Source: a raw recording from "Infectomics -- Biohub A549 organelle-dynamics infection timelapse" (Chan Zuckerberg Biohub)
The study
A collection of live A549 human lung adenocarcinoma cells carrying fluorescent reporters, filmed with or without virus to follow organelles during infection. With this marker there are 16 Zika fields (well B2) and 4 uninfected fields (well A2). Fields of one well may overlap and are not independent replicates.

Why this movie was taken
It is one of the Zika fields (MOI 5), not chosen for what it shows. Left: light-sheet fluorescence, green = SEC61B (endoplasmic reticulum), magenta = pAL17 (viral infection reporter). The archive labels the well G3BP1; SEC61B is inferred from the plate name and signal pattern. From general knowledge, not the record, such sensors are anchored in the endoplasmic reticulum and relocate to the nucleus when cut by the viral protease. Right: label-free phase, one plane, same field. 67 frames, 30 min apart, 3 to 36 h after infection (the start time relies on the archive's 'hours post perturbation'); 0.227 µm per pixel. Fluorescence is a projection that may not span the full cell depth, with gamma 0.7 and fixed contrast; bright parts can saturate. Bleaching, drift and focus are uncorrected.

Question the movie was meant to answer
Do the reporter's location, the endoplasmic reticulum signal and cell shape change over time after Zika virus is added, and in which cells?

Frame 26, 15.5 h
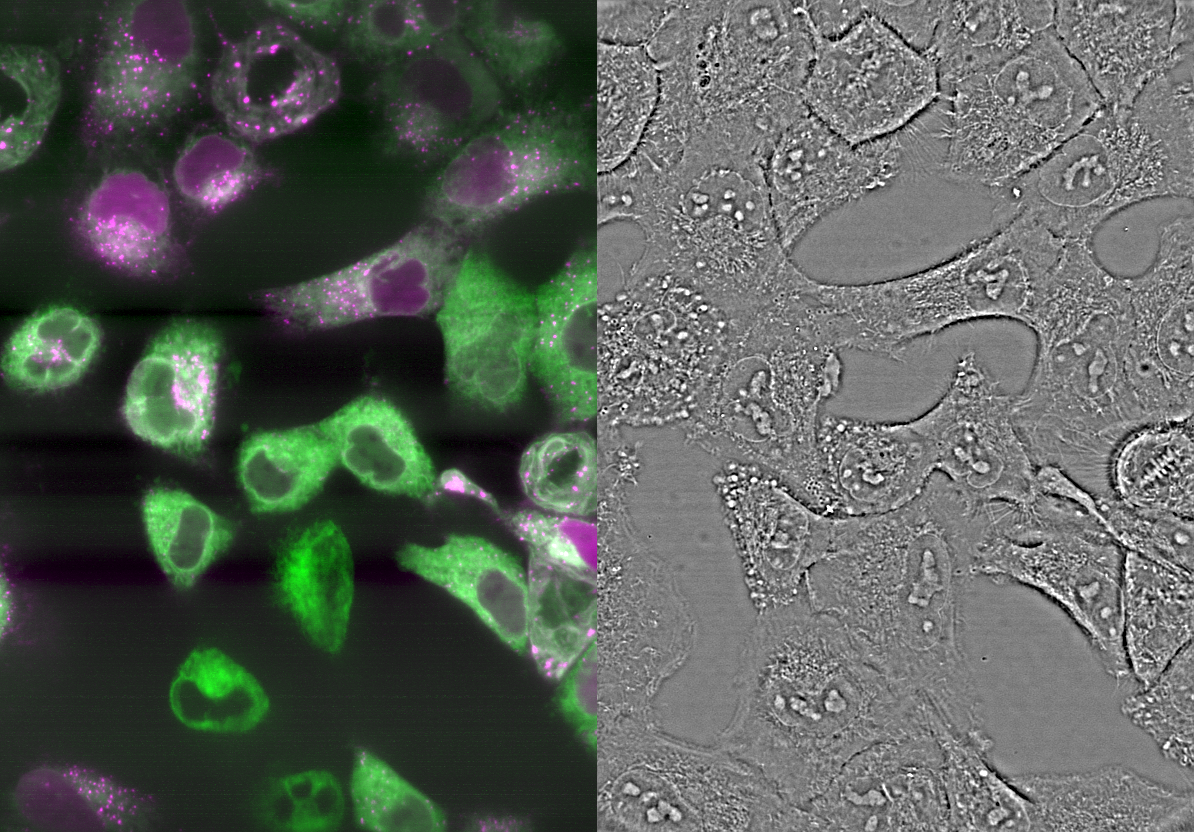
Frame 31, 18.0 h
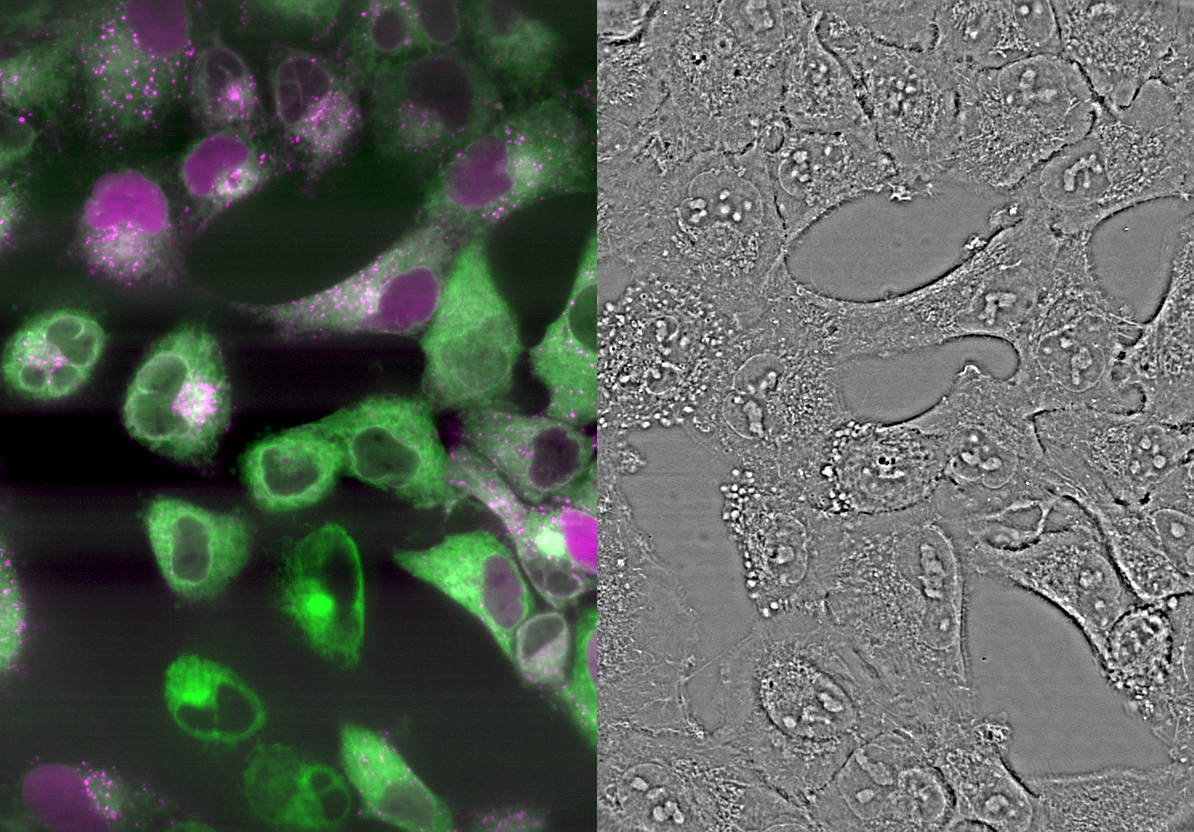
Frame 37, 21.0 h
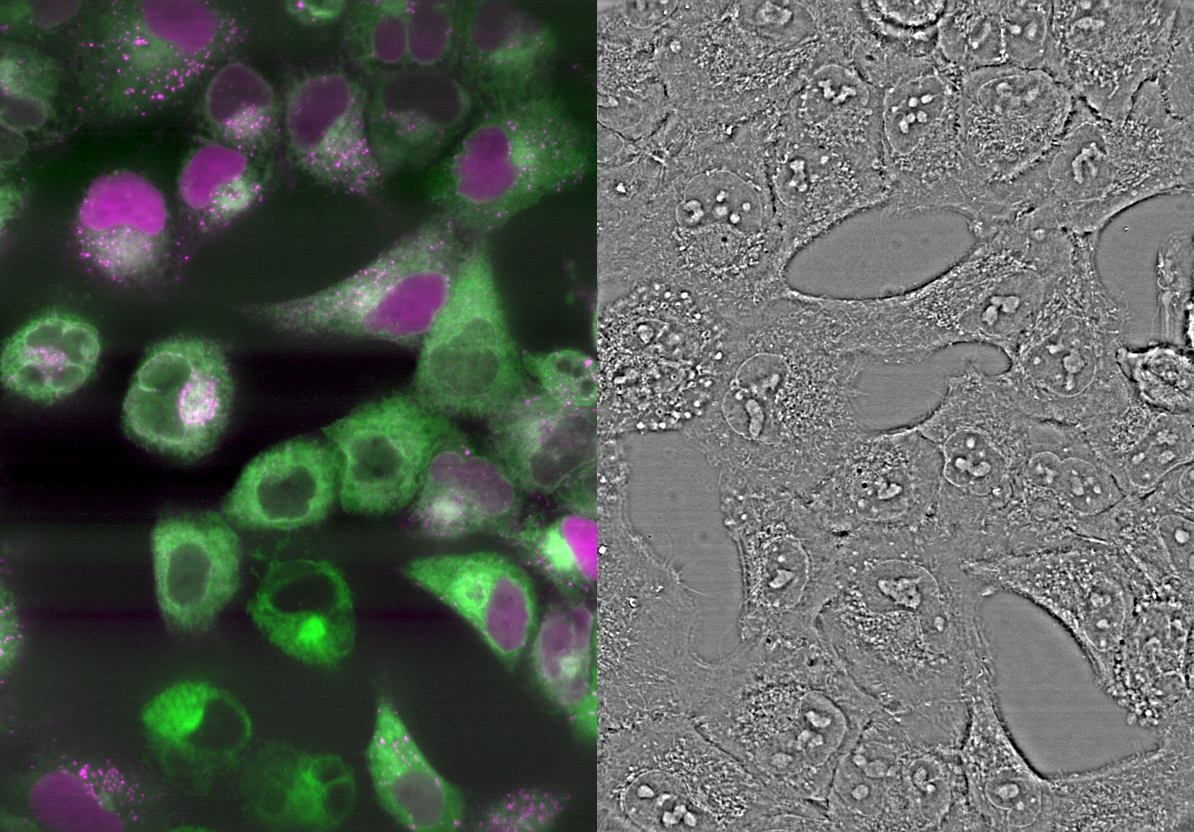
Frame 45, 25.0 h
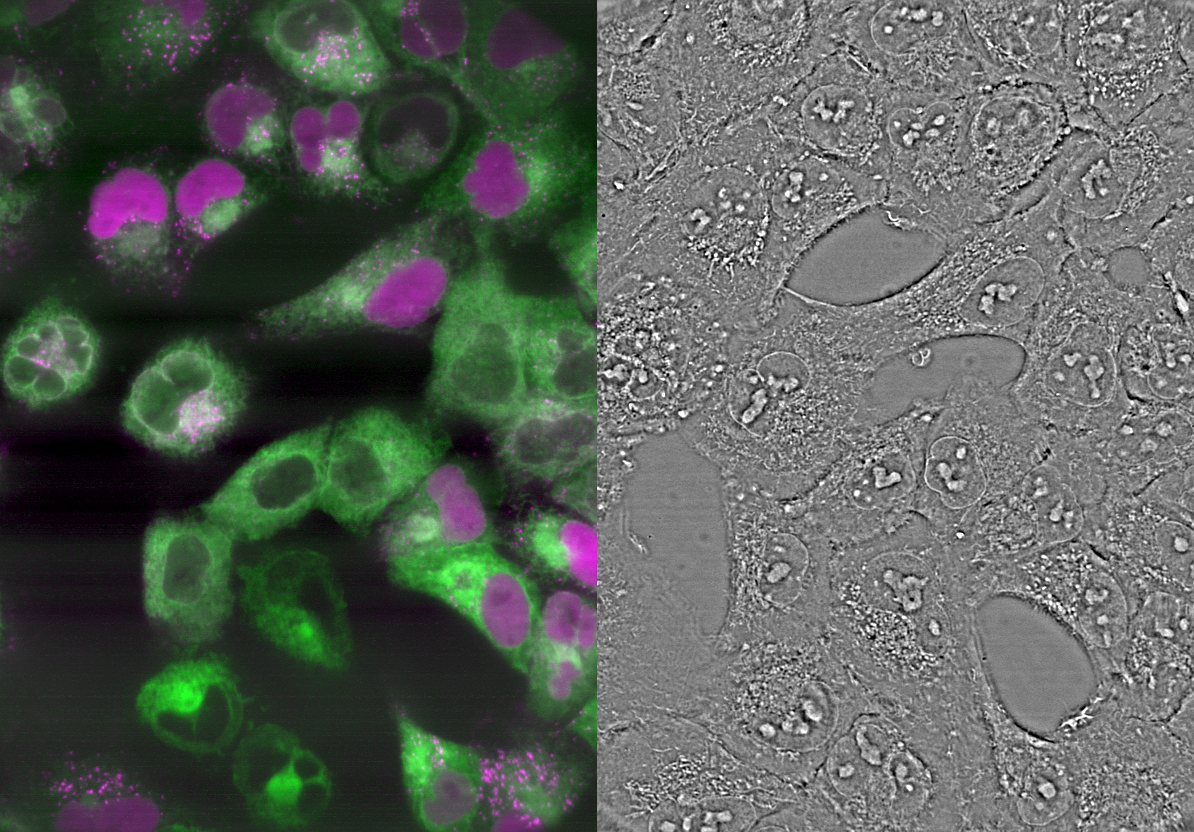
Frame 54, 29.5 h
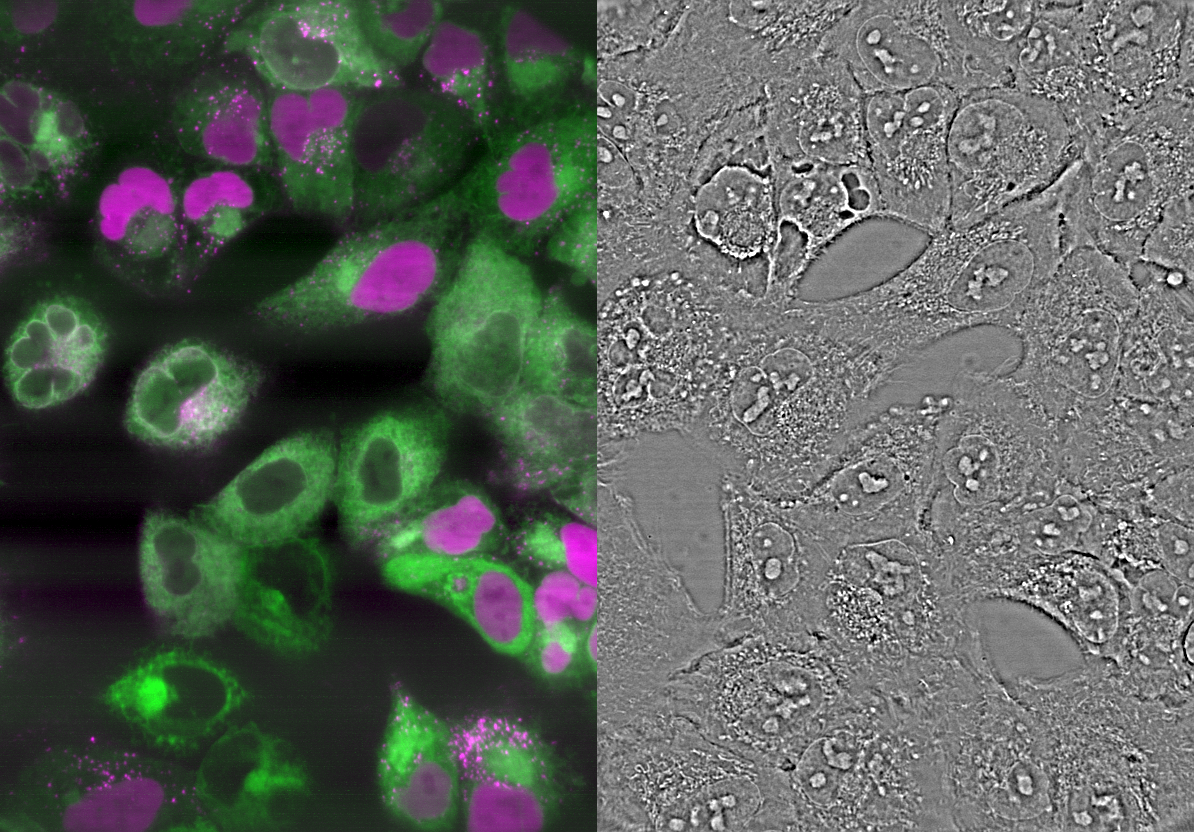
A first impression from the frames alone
Nuclear pAL17 rises more than the visible cytoplasmic pool seems able to supply. Seen: the wedge-shaped cell has little visible cytoplasmic pAL17 early on, yet its nucleus becomes strongly positive from about 17-21 h and stays so to the end. The upper-left daughters brighten at least fourfold and keep rising for many hours. Inference: the switch may be more than relocation of existing reporter; cleavage could stabilise a normally short-lived membrane-bound form, newly made reporter could be cut continuously, or expression could rise. If so, nuclear brightness reports the integral of synthesis and cleavage, not protease activity at that moment. A concentrated nuclear pool can also simply look brighter than a spread ER pool, and gamma and saturation distort the comparison.

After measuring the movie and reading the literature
Most nuclei fill from existing sensor, some exceed
In six of eight Zika-exposed cells measured, the sensor already in the cell is about enough to explain the bright nucleus, including the four the first reader pointed to, but in two other cells the nucleus alone ended brighter than the whole cell had been shortly before, so relocation may not be the whole story.

The main limit first: the deposited images cannot separate longer reporter life from more synthesis, and depth and bleaching are uncontrolled. What can be run is the reader's own refuting test, whether whole-cell reporter stays constant while its nuclear fraction rises.

The nuclear rise is real in 4 of 4 named cells, 2.4- to 7.4-fold in linear units. It also occurs in two other fields of the infected well and not in two uninfected fields.

For the named cells the supposed shortage is not established. The wedge cell is full of reporter when the red channel is viewed alone; SEC61B outshines it in colour. Between about frame 26-31 and frame 60, totals change 0.94-fold in the wedge, 0.64 and 1.10 in the two daughters and 1.08 in the sister (1.28 from its minimum). Four non-switching cells, two of them uninfected, span 0.68-1.30.

The balance is not clean. Of six cells split into nucleus and cytoplasm, loss covers gain in three and falls short in three: right daughter +264/-232, sister +364/-311 and, in another field, Q +238/-22. Choice of window changes the answer for the wedge and enlarges the deficit for the sister.

Four further cells sharpen this. T and V do not rise (0.81, 0.93). Q rises 320 to 569 and X 579 to 1138, outside the non-switching range. In both, the late nucleus alone is brighter than the whole cell shortly before. Bleaching and saturation would hide, not create, such a rise. Other measurement faults could create it: Q was brighter at frame 15 (461), so its gain is only 1.23-fold from there; X gains green as well, partly from neighbours. A projection that misses depth, or moving light-sheet shadows, could produce part of it. A full-depth maximum projection should lower rather than raise the total on moving into a thick nucleus (inference).

So, in 6 of 8 cells, relocation with ordinary turnover is enough within what these images can resolve; in 2 of 8 it may not be. Stabilisation, raised expression or imaging geometry could each explain those two, and none was tested. Field totals show no infection-specific increase, though they are a weak test.

A slow nuclear climb is expected from sensors of this design: PMC9640912 reports a roughly linear increase and PMC12336820 shows the timing depends on cleavage sequence. Neither gives a whole-cell balance in the passages read. The record has no paper. Verdict: mostly ordinary relocation, with a thin, unexplained minority.

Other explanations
1. Cleaved reporter outlives the membrane-bound form. For: Q and X; nuclear gain over loss in 3 of 6; fading puncta. Against: 6 of 8 totals do not rise beyond controls. About 30% as a material effect in some cells. 2. Reporter expression rises in some cells, viral or not. Fits Q and X equally well; about 25%. 3. Continuous cutting of newly made reporter: likely everywhere, but at unchanged synthesis and lifetime it alone does not raise the total. 4. Measurement: projection depth, moving light-sheet shadows, outlines. X's green also rises, 457 to 869 from f26 to f54, and its outline takes in neighbouring green, so X is weaker than its number; Q's green rises only 1.18x against 1.78x red, but Q's own total fell from 461 to 320 before rising. About 25% that both excesses are mainly this. 5. Gamma or saturation: rejected for the named nuclei; late T and X nuclei are partly saturated, which underestimates them. Rivals are not mutually exclusive.

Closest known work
PMC9640912 (opened, passages; FlavER, dengue, U2OS) is nearest: same design class; nuclear reporter relative to ER signal rises roughly linearly from about 8 h, absent in mock. No whole-cell total in the passages read. PMC12336820 (opened, passages): nuclear intensity climbs for hours, timing depends on the cleavage sequence; no whole-cell balance in the passages read. PMC7600424 (opened, passages; coxsackievirus): measures whole-cell and nuclear signal but normalises nucleus to cytoplasm. PMC7851548: not in the open collection, not read. PMC11203561: search abstract only. Left over as new: only the cell-to-cell difference in whether total reporter rises, which rests on 2 cells.

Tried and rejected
My first draft, that nuclear gain always matches cytoplasmic loss, was rejected after measuring four more cells and recounting. Field totals are too affected by cell number, spreading and death to decide. A first version of that script gave no output. Uninfected mean signal falls 40-50% but mixes bleaching, spreading and division, so no bleach correction was applied. Frame 37 nuclear masks in three cells were oversized and not used. T at f22-26 is cut by the panel edge, X at f60 takes in a neighbour; neither is used for ratios. Upper sister excluded from totals because it runs into neighbours. Red/green ratio rejected as a correction because green falls faster in several cells.

